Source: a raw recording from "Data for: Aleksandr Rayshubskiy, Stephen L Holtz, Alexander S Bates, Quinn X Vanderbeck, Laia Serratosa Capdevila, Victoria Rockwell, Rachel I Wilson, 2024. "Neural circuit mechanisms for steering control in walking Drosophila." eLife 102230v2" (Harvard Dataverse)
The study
The paper concerns neural control of steering in walking Drosophila. This part of the deposit holds 177 volumetric two-photon trials of the central complex, from four experimental and four control flies.

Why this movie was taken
It is one trial of many, not chosen for what it shows, and may be uneventful. Experimental fly 23, trial 15, living, inferred to be tethered on a ball. Inferred from file labels: GCaMP6f (brighter when calcium rises) in E-PG compass neurons, and the ATP-gated channel P2X2 in P-EN1 neurons; controls lack the P-EN1 driver. Top: green is channel 1 (inferred GCaMP6f), magenta the red detector (source unknown). Bottom: green dF/F of the same field, black-red-yellow-white for 0 to 3.6, relative to each pixel's 20th percentile. 250 frames, 0.2421 s each, 0 to 60.5 s. Pulses inferred to be pump puffs (presumably ATP; dose and site not recorded) at 6.5, 16.2, 29.6 and 55.4 s. Each frame averages 3 volumes of 16 planes, so depths overlap. Smoothed; no motion correction, so brain movement can change dF/F. Neuropil, orientation and scale unknown; walking not shown.

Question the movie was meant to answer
Does the green signal change during the trial, where and when, and does any change bear a relation to the logged pulses?

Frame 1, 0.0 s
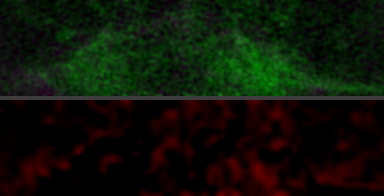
The neurons being imaged are inferred to be E-PG cells, the fly's compass. In other work, these cells form a ring attractor: each has dendrites in one wedge of the ellipsoid body and sends an axon to the protocerebral bridge and the gall, and mutual excitation with broad inhibition sustains one local bump of activity that tracks heading (PMC5440168). P-EN1 cells receive E-PG input in the bridge and project back to the ellipsoid body with an offset, exciting E-PG cells there, so when the fly turns they push the bump around. Fly taste neurons respond to applied ATP only if P2X2 is driven in them (PMC7237442), so ATP should depolarise only cells carrying the channel, here presumably P-EN1. The puffs therefore test whether driving P-EN1 shifts or recruits E-PG activity.

Before the first pulse, the E-PG population looks quiet. GCaMP6f outlines two diffuse territories flanking a dimmer middle. Other flies in this deposit show more of the same structure as a ring with a dark centre, so these are probably two flanks of the ellipsoid body, with the dim middle its central hole and the lower arc outside the field. One flank is brighter, but resting brightness also depends on expression and depth. The dF/F is weak and scattered, slightly stronger in and around the brighter territory, with no clear bump above noise.

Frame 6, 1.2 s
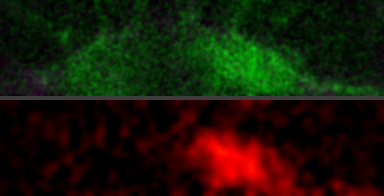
Calcium has risen sharply in one group of the inferred E-PG neurons, more than five seconds before the first pulse, so the circuit produced this itself. The neurons stay near baseline until about 0.7 s. A faint rise then appears in the brighter territory at 1.0 s, toward its midline side, and by 1.2 s it has strengthened and spread across much of that territory, with dF/F reaching roughly 1. The opposite territory shows no matching rise. Because the tissue outline barely moves while the GCaMP6f signal brightens, brain motion is an unlikely cause.

Such a fast, local onset probably reflects a burst of firing in neighbouring cells, perhaps an activity bump forming or strengthening as the fly starts to move or turn, though walking is not shown. In other work, a compass bump occupies one sector of the ellipsoid body at a time, while bumps in the bridge come in matched pairs. This one-sided response therefore suits one flank of the ellipsoid body ring.

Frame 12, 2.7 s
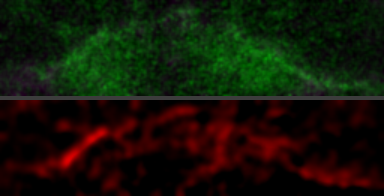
The burst in the inferred E-PG neurons ends, with no pulse involved. Their calcium stays high until about 1.5 s, peaking at dF/F a little above 1, then falls by 1.9 s and is mostly gone by 2.4 s. A drop over under a second is about what GCaMP6f would show if firing stopped or fell sharply near 1.5 s, as calcium is cleared and the indicator releases it. The opposite territory never brightens as a whole, so the activity does not visibly pass across the midline.

In other work, a compass bump normally persists, though it weakens when the fly stands still. Here it may have collapsed to low amplitude, or moved into tissue outside the field, which cuts through both territories. The thin streaks at 2.7 s follow the tissue borders and the lateral process, so they probably reflect slight brain movement rather than newly active cells.

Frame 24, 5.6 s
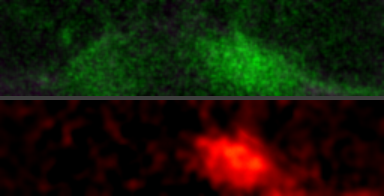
The inferred E-PG neurons start a second burst in the territory that was active before, and it is again spontaneous, since the first pulse is still 0.9 s away. The population stays near baseline from 2.7 to 4.1 s. Calcium shows a hint of a rise at 4.6 s, a patchy but clear one by 5.1 s, then climbs steeply to a dF/F of roughly 1.5 by 5.6 s, a little above the first burst. The opposite territory again does not join in.

The activity builds in place, with no visible sweep from a neighbouring region. That slightly favours a bump whose amplitude waxes and wanes at a similar heading, perhaps with bouts of walking, over one that left the field and returned, though a fast jump could be missed. The border streaks fluctuate and fade as the burst grows, still consistent with small brain movements.

Because this rise precedes the puff, high calcium just after 6.5 s would not by itself show a P-EN1 effect.

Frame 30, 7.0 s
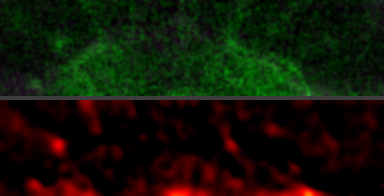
The second E-PG burst peaks just before the first pulse, then vanishes just after it as activity appears at the field's lower edge. Calcium holds near its 5.6 s level until 5.8 s, climbs steeply to a dF/F of about 3 by 6.3 s, and is only slightly lower at 6.6 s. Since the pulse is logged at 6.5 s, the rise is spontaneous. By 6.8 s dF/F is near 0.5, and by 7.0 s the patch is gone. The opposite territory keeps its resting GCaMP6f signal but shows no matching burst. Meanwhile a signal builds at the midline lower edge, where the ring's central hole meets the field border, reaching about 1.2 by 7.0 s.

This is what P-EN1 drive could do: excite E-PG cells in the lower arc, moving the bump there while inhibition silences its old site. About three quarters of the calcium goes within one frame, against roughly a third per frame as the first burst ended. The brain does jolt toward the lower edge, by about 2% of the field's width, which explains the sinking lateral process. However, that is small beside the patch, and a shift in that direction carries lower tissue out of view. A similar jolt at 2.2 to 2.9 s brought no lower-edge signal. Movement therefore contributes but is an unlikely main cause. A chance ending remains possible from one pulse.

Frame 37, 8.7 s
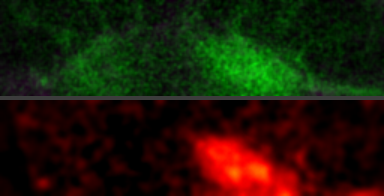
The E-PG burst returns abruptly in the same territory about 2.2 s after the pulse. The inferred E-PG neurons there stay near baseline through 8.5 s, then calcium jumps to a dF/F of about 1.5 to 2 within one frame. The opposite territory again shows no matching rise.

GCaMP6f can rise this fast when cells resume firing, so P-EN1 drive may have pushed the bump out and then released it. The midline signal at the field's lower edge, strongest at 7.3 to 7.5 s, fades by 8.5 s and seems to slide toward the usual territory as it weakens, as the edge of a displaced bump might on its way back. A bright crescent along the outer border rises and fades with it. That crescent follows a curved process faintly visible there at rest, so it is probably neurites of the newly active cells, although a small change in depth could also brighten it. The crescent has mostly faded before the patch reappears, and the brain barely shifts between 8.5 and 8.7 s, so brain movement does not explain the return. With one pulse, the gap cannot yet be credited to P-EN1.

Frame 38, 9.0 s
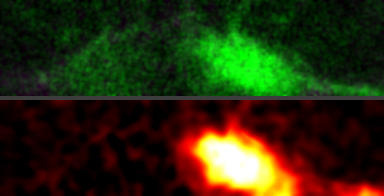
The E-PG burst more than doubles within one frame, about 2.5 s after the pulse. Calcium in the active territory climbs from a dF/F of 1.5 to 2 to the top of the scale, at or above 3.6 across its core, which exceeds the pre-pulse peak of about 3. The lateral process brightens with it, as E-PG axons bound for the gall might, and a thin spur appears on the upper border, perhaps neurites of the same cells. The opposite territory stays near baseline or dims slightly.

The territories keep much the same outline while this one brightens strongly, so most of this step is probably real firing. The E-PG cells may be firing harder after release from inhibition, as a P-EN1-displaced bump returns, or because the fly has started moving. With spontaneous bursts already seen here, one pulse cannot separate these.

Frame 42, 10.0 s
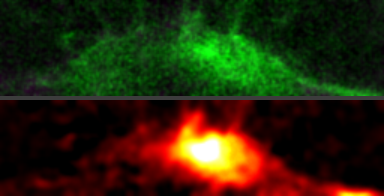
The E-PG burst is now shifting toward the midline as well as weakening, the clearest sign so far of activity moving smoothly through the population. Calcium spreads a little further at 9.2 s. From 9.5 s the lateral flank dims while the midline flank brightens, and by 10.0 s the saturated core has shrunk to a small spot nearer the midline. A faint rise, well below the core, extends across the midline into the near part of the opposite territory and weakens with distance. The upper border and its spur barely shift, so brain movement alone is unlikely to explain the loss on one side and gain on the other.

Neighbouring E-PG cells taking over firing is how a compass bump would move, perhaps during a turn, with P-EN1 input pushing it. That weakens the fixed-heading reading from 5.6 s. At about 3 s after the puff, though, a spontaneous turn is equally plausible. The lateral process stays bright, possibly because calcium clears more slowly there or other cells contribute.

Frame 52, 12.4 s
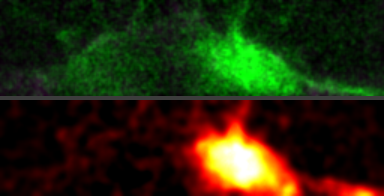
The E-PG activity drifts a little further toward the midline and weakens, then reverses and strengthens laterally. From 10.0 to 11.2 s the lateral flank loses most of its raised calcium and the core shrinks to a dF/F of about 3, while a faint rise averaging about 0.3 persists across the midline into the opposite territory. The patch spreads laterally at 11.7 s, saturates broadly at 11.9 s, and by 12.4 s its midline flank has roughly halved. The faint rise across the midline fades as well.

The midline spur dims while a more lateral one brightens, as if neighbouring E-PG neurites take over. That supports a mobile bump whose trailing edge briefly reached the opposite flank, perhaps following a turn one way and then back. The lateral process dims and partly recovers with the lateral flank, so it may belong to those cells rather than simply clearing calcium slowly, as I suggested at 10.0 s. Slight border changes mean brain movement may contribute.

The reversal comes about 5 s after the puff, with no new pulse, so ongoing circuit activity is a likelier cause than P-EN1 drive.

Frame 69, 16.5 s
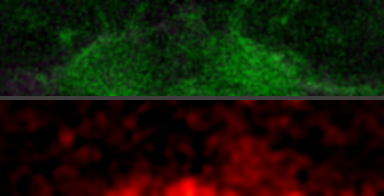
The E-PG burst fades slowly on its own, and what remains disappears around the second pulse, repeating the sequence seen at the first. Calcium falls from saturation at 12.4 s to a dF/F of about 1.5 by 14.6 s, with the lateral process dimming too, so firing probably tapers. It then holds near that level, and at 15.8 s a second focus stands out on the midline flank. By 16.5 s, 0.3 s after the pulse, the patch is near 0.5 while a signal of about 1.2 appears at the field's lower edge, at the midline and extending below the opposite territory.

Two losses around two pulses make the chance ending raised at 7.0 s less likely. P-EN1 drive could be displacing the bump into the lower arc of the ring, mostly outside the field. This time the brain hardly moves as the switch occurs, and the opposite territory's resting GCaMP6f signal does not change. That favours a real shift of activity over movement of the whole brain, although a small change in depth is not excluded. Control flies lacking the P-EN1 driver would help test the P-EN1 part.

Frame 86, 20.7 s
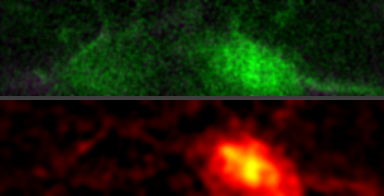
The inferred E-PG neurons stay silent after the second pulse, then fire again in the same territory. By 17.3 s their patch is gone, while dF/F reaches about 2.3 at the midline lower edge and 2.4 in a thin crescent along the territory's outer border. Both fade through 18.5 s and are weak by 19.2 s. The territory is still near baseline at 19.9 s, begins to rise at 20.2 s, and at 20.7 s its core reaches about 2.7 and the lateral process brightens slightly. The opposite territory does not join in.

The crescent lies on the curved process seen there at rest and brightens in place, so it probably marks neurites of the cells active at the lower edge rather than a bulging border. The lower-edge signal could be a displaced bump, though this time no activity visibly travels back from it. The silence outlasts both signals and the brain is nearly still, so a real pause in firing is plausible. The return begins about 4 s after the pulse rather than 2.2 s, which suggests that ongoing circuit activity or behaviour helps set its timing.

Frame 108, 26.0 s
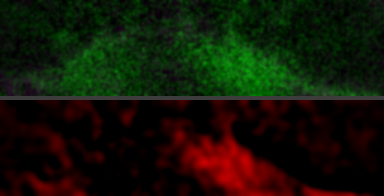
The inferred E-PG neurons keep firing in the same territory, but their output shifts and wanes with no pulse logged since 16.2 s. Calcium peaks at a dF/F of about 3 at 21.6 to 21.9 s as the patch spreads toward the midline, then swings back laterally by 22.6 s while still near 2.8. It falls to about 1 by 24.3 s, recovers to about 2 by 25.0 s with its strongest spot on the midline flank, and drops to about 1 by 26.0 s. The opposite territory does not join in.

The back-and-forth within a second is what a mobile bump would do as the fly makes small turns one way and then the other, though the patch never travels far. The decline after it probably reflects tapering firing, and the rebound suggests renewed drive to these cells, perhaps as walking changes.

The last drop is less certain: the lateral process sinks toward the lower edge and dF/F goes dark along the upper lateral border, as the brain moves. Because no puff occurs then, the fly itself may cause such movement.

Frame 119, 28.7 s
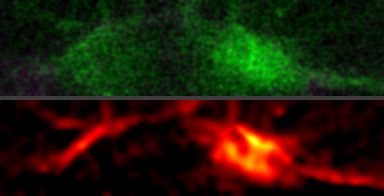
The inferred E-PG neurons let their firing run down to a low level, then burst again about 0.9 s before the third pulse. Calcium rises slightly to a dF/F of 1.2 at 26.5 s, falls to about 0.6 by 27.2 s, recovers to about 1 through 28.2 s, and reaches 2 to 2.5 by 28.7 s. The dark upper lateral border has mostly filled in by 27.0 s while calcium stays low, so the decline I doubted at 26.0 s probably includes a real drop in firing.

The new burst sits further from the midline than the weak activity at 26.0 s, and GCaMP6f brightens strongly within the territory, so renewed firing is likely. Streaks along the opposite territory's outer border, whose interior stays dark, and along the lateral process show that tissue has moved too, so the lateral shift and the patch's uneven texture are less certain. One explanation is that a bout of fly movement both shifts the brain and drives the compass cells. As at the first pulse, high calcium now precedes the puff.

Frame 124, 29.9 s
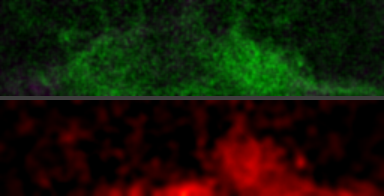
The inferred E-PG neurons strengthen their burst up to the third pulse, then lose it within about half a second while the lower edge lights up. Calcium falls slightly at 28.9 s, then spreads toward the midline and reaches a dF/F of about 2.5 by 29.4 s. At 29.6 s, the logged pulse time, it has eased to about 2, so whether that first dip precedes the puff is unresolved. By 29.9 s the patch is near 0.8, while the midline lower edge rises to about 1.2. The opposite territory shows no matching burst.

This third loss around a pulse makes coincidence unlikely, and the repeated lower-edge signal suits P-EN1 drive displacing the bump or recruiting inhibition. The brain is moving too: it had shifted upward by about 2% of the field's width before the puff and now settles back, so the opposite border's streaks vanish and the lateral process sinks. That return carries tissue out across the lower edge, and the lower edge stayed dark throughout the upward shift that brought tissue in. Movement therefore cannot produce the lower-edge signal, though it may blur the size of the loss. Whether P-EN1 causes the change still needs flies without the driver.

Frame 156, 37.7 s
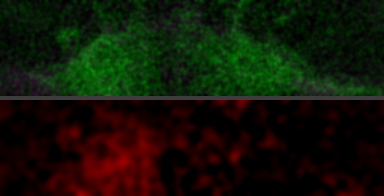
The inferred E-PG neurons of the opposite territory become active without the usual ones for the first time in this trial. After the third pulse the usual patch is gone, and the border crescent (about 2.4 at 31.1 s) and midline lower-edge signal return, then fade over about three seconds. The usual cells revive weakly at 33.8 s, to about 0.6, and are quiet by 34.3 s with no new pulse. A faint band then shows at the lower edge on the opposite side of the midline, and at 35.5 s calcium reaches about 1 at the lower edge below the opposite territory. It spreads up into that territory by 36.0 s, dips at 36.9 s, and is near 0.7 again at 37.7 s.

The order, from the lower edge up into the flank, suggests a bump travelling through the lower arc outside the field and into cells representing another heading, with inhibition keeping the rest quiet. The earliest step is close to noise. The rise fills the territory's interior while the brain is nearly still, making movement an unlikely cause.

At about 6 s after the puff, and after a weak return to the old site, a turn or spontaneous drift seems likelier than direct P-EN1 drive, though a delayed effect is possible.

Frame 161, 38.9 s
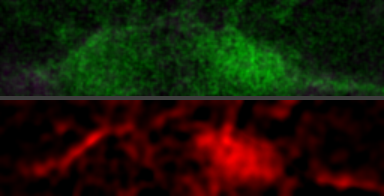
The inferred E-PG activity returns to its usual territory as the opposite territory falls quiet, reversing the switch seen by 37.7 s. The opposite cells' calcium, about 0.7 at first, weakens from 37.9 s and has lost its interior patch by 38.4 s. The usual cells then jump from near baseline at 38.6 s to a dF/F of about 1.2 at 38.9 s. Only one side is strongly active at a time, as expected of a single bump held by mutual inhibition.

A faint rise around the midline flank from 38.1 to 38.6 s could be the bump crossing, but it is close to noise. Border streaks, and later the lateral process, light up before the burst, so tissue has moved too; the same streaks accompanied the 28.7 s burst. This fits a fly movement that both shifts the brain and engages the compass cells, though walking is not shown. At over 9 s after the last pulse, P-EN1 drive is an unlikely trigger.

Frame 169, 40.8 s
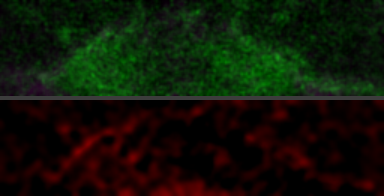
The inferred E-PG neurons end this burst without a pulse, the last puff being nearly 10 s earlier. Calcium peaks at a dF/F of about 1.6 at 39.1 s, has more than halved by 39.6 s, and is close to baseline by 40.1 s. The decay is reasonable for GCaMP6f after firing stops or drops sharply, so the circuit or the fly's behaviour can end a burst quickly. The opposite territory does not take over as a group, so the alternation seen before does not simply continue.

A weak signal then builds at the midline lower edge, faint at 40.6 s and about 0.6 by 40.8 s. It may be a bump emerging at another heading, or tissue entering as the brain shifts. Either way, such a signal is not exclusive to puffs, although here it is weaker and trails the loss by about a second. The opposite border's streak outlasts the burst, so movement and firing are not tightly coupled.

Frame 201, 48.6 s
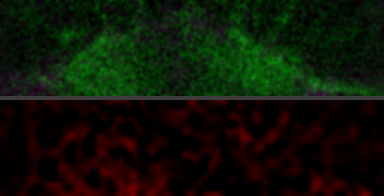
The inferred E-PG neurons stay in a low-activity state, with no strong burst in the frames seen and no pulse logged since 29.6 s. The faint activity that appears favours the opposite territory: calcium rises there on the midline flank to a dF/F of about 0.7 at 43.5 s, is weaker and confined to the lower edge by 44.7 s, and returns low in the territory at 47.4 s. The usual cells show only a diffuse rise of about 0.5 at 45.9 s, when the opposite interior is weak. By 48.6 s both are close to baseline.

This could be a low-amplitude bump resting mainly at another heading or near the field's lower edge, as in a fly standing still, though walking is not shown. The 43.5 s rise fills tissue without a border streak, favouring real firing; at 47.4 s the streak returns, so movement may contribute. These signals are barely above noise, and brief bursts between frames could be missed. If quiet persists, the last pulse will test the circuit from a low baseline.

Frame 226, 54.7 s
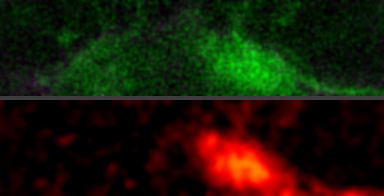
The inferred E-PG neurons of the usual territory leave their quiet state and burst again, starting about 1.7 s and peaking about 0.7 s before the last pulse, some 25 s after the previous puff. A faint rise low in the opposite territory persists to about 50.5 s, and by 52.7 s both territories are near baseline. Calcium then reaches a dF/F of about 0.8 across the usual cells by 53.7 s, holds a little above 1, and reaches about 2 by 54.7 s, growing in place. The opposite GCaMP6f signal dims by about a tenth from its 50 to 52 s level, as competing inhibition might produce, though a depth shift could too. The lateral process brightens but also sinks slightly, so its rise may be partly movement.

This removes the low-baseline test I anticipated at 48.6 s. It also means all four pulses meet these cells already active, three of them after a fresh burst. That may be chance, but if puffs were timed to behaviour or activity, a burst's natural end would be harder to separate from a P-EN1 effect.

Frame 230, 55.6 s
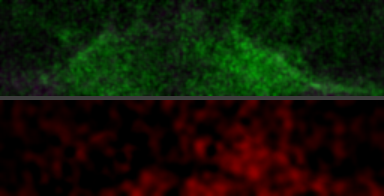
The inferred E-PG neurons begin shutting down this burst before the fourth pulse, so the puff cannot have started the decline, but the fall steepens just after it. Their calcium slips from a dF/F of about 2 at 54.7 s, with its strongest spot moving slightly toward the midline, then falls to about 1.5 at 55.2 s and 1.1 at 55.4 s, the logged pulse time. By 55.6 s it is near 0.5. The earlier steps lose about a fifth to a quarter of the signal per frame and resemble GCaMP6f decay as firing tapers from about 54.9 s; the last step loses about half, more than in the spontaneous endings at 1.5 and 39.1 s.

This burst shows that a natural ending can overlap a pulse, so the loss alone is weaker evidence here than at 29.9 s. A weak lower-edge signal of about 0.5 does appear at 55.6 s on both sides of the midline, as after the other pulses. The brain stays nearly still and the opposite interior's resting signal is unchanged, so a displaced bump now looks likelier than puff-locked brain movement.

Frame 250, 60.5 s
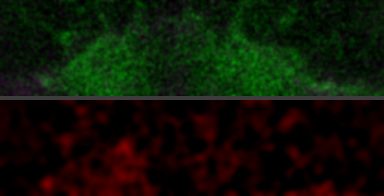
The response after the fourth pulse matches the earlier three, although this burst was already ending. By 56.4 s the usual E-PG territory is dark, while dF/F reaches about 1.3 at the lower edge, from the midline to below the opposite territory, and about 1 in the outer-border crescent. The lower-edge signal peaks near 1.5 at 56.6 s and is gone by 58.1 s, the crescent soon after. The usual cells revive weakly to about 0.6 at 58.8 s. They are near baseline by 59.8 s, and a patchy rise of about 0.5 in the opposite territory at 60.5 s is barely above noise.

The burst's decline may be spontaneous, but a lower-edge signal after all four pulses, and never as strong without one, is unlikely to be chance. It fits P-EN1 drive moving the E-PG bump into the lower arc of the ring. The crescent lights up along a process already present at rest, and the brain shifts by less than 1% of the field's width here, while larger shifts away from the pulses brought no such signal. Movement is therefore a poor explanation, although a small change in depth remains possible. Strong bursts between pulses show that the circuit also changes spontaneously; without recorded puff contents or matched controls, this trial alone cannot prove a P-EN1 effect.

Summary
In other work, E-PG neurons sustain one activity bump that tracks heading, and P-EN1 neurons push it round as the fly turns (PMC5440168). The field probably shows the upper part of the ellipsoid body ring. Here the inferred E-PG cells alternated between near silence and strong bursts, almost always in one flank. They burst spontaneously at 1.2 s and again from 5 s. That burst was lost around the first pulse (6.5 s) as activity appeared at the lower edge, returned at 8.7 s, and saturated the dF/F scale at 9.0 s. Activity then shifted toward the midline by 10.0 s and back by 12.4 s, suggesting a mobile bump. It tapered, vanished around the second pulse (16.2 s), and returned from 20.2 s. A burst begun at about 28.4 s was lost around the third pulse (29.6 s). Weak activity entered the opposite flank from the lower edge at 35.5 s and held until about 38 s, then the usual flank fired by 38.9 s. After a quiet period, a burst from 53.7 s was already fading at the fourth pulse (55.4 s). By 60.5 s both flanks were near baseline.

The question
Largely answered. The green signal clearly changes, mainly in one flank (1.2, 9.0, 20.7, 38.9 and 54.7 s), often without a recent pulse. All four pulses were followed by a dark usual flank and a rise at the lower edge near the midline (7.0 to 7.5, 16.5 to 17.3, 29.9 to 31.1 and 55.6 to 56.9 s), larger than any lower-edge rise there away from pulses. Brain movement is an unlikely cause: it was slight at the second and fourth pulses, ran the wrong way at the first and third, and equal or larger shifts without a puff, here and in a no-puff trial of this fly, gave no such signal. A small depth change is not excluded. In two other P-EN1-driver flies with more of the ring in view, nearly every pulse moved activity toward the lower arc. In one driver-less control, pulses changed nothing visible, but no clear bump was there to displace. P-EN1 drive moving the bump is thus the best reading, not a proof: puff contents and site are unrecorded, and the fourth burst was falling before its pulse. Recovery varied: strong at about 2 and 4 s, weak by about 4 s after the third and 3.4 s after the fourth.

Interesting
1. Weak activity rose from the lower edge into the opposite flank while the usual cells were quiet (35.5 to 38 s). This could be one bump travelling through the unseen lower arc, held single by mutual inhibition. Confidence is low to moderate, because it happened once. Imaging the whole ring, with heading recorded, would test it.

2. Spontaneous bursts rose and collapsed within seconds (1.2 to 2.4 s, 38.9 to 40.1 s). Bump amplitude may follow walking or arousal, or the bump may have left the field. The bursts are fairly certain; their cause is not. Aligning all 177 trials to walking speed would help, with a wider field to track the bump.

3. After each pulse a crescent along the usual flank's outer border brightened and faded with the lower-edge signal. It lies on a process visible at rest, so it may be neurites of the cells recruited in the lower arc. Confidence is moderate, since a depth shift could also brighten it. Single-plane imaging with a calcium-independent fluorophore, and pulse-aligned averages of all driver and driver-less flies, would test both this and the P-EN1 link.

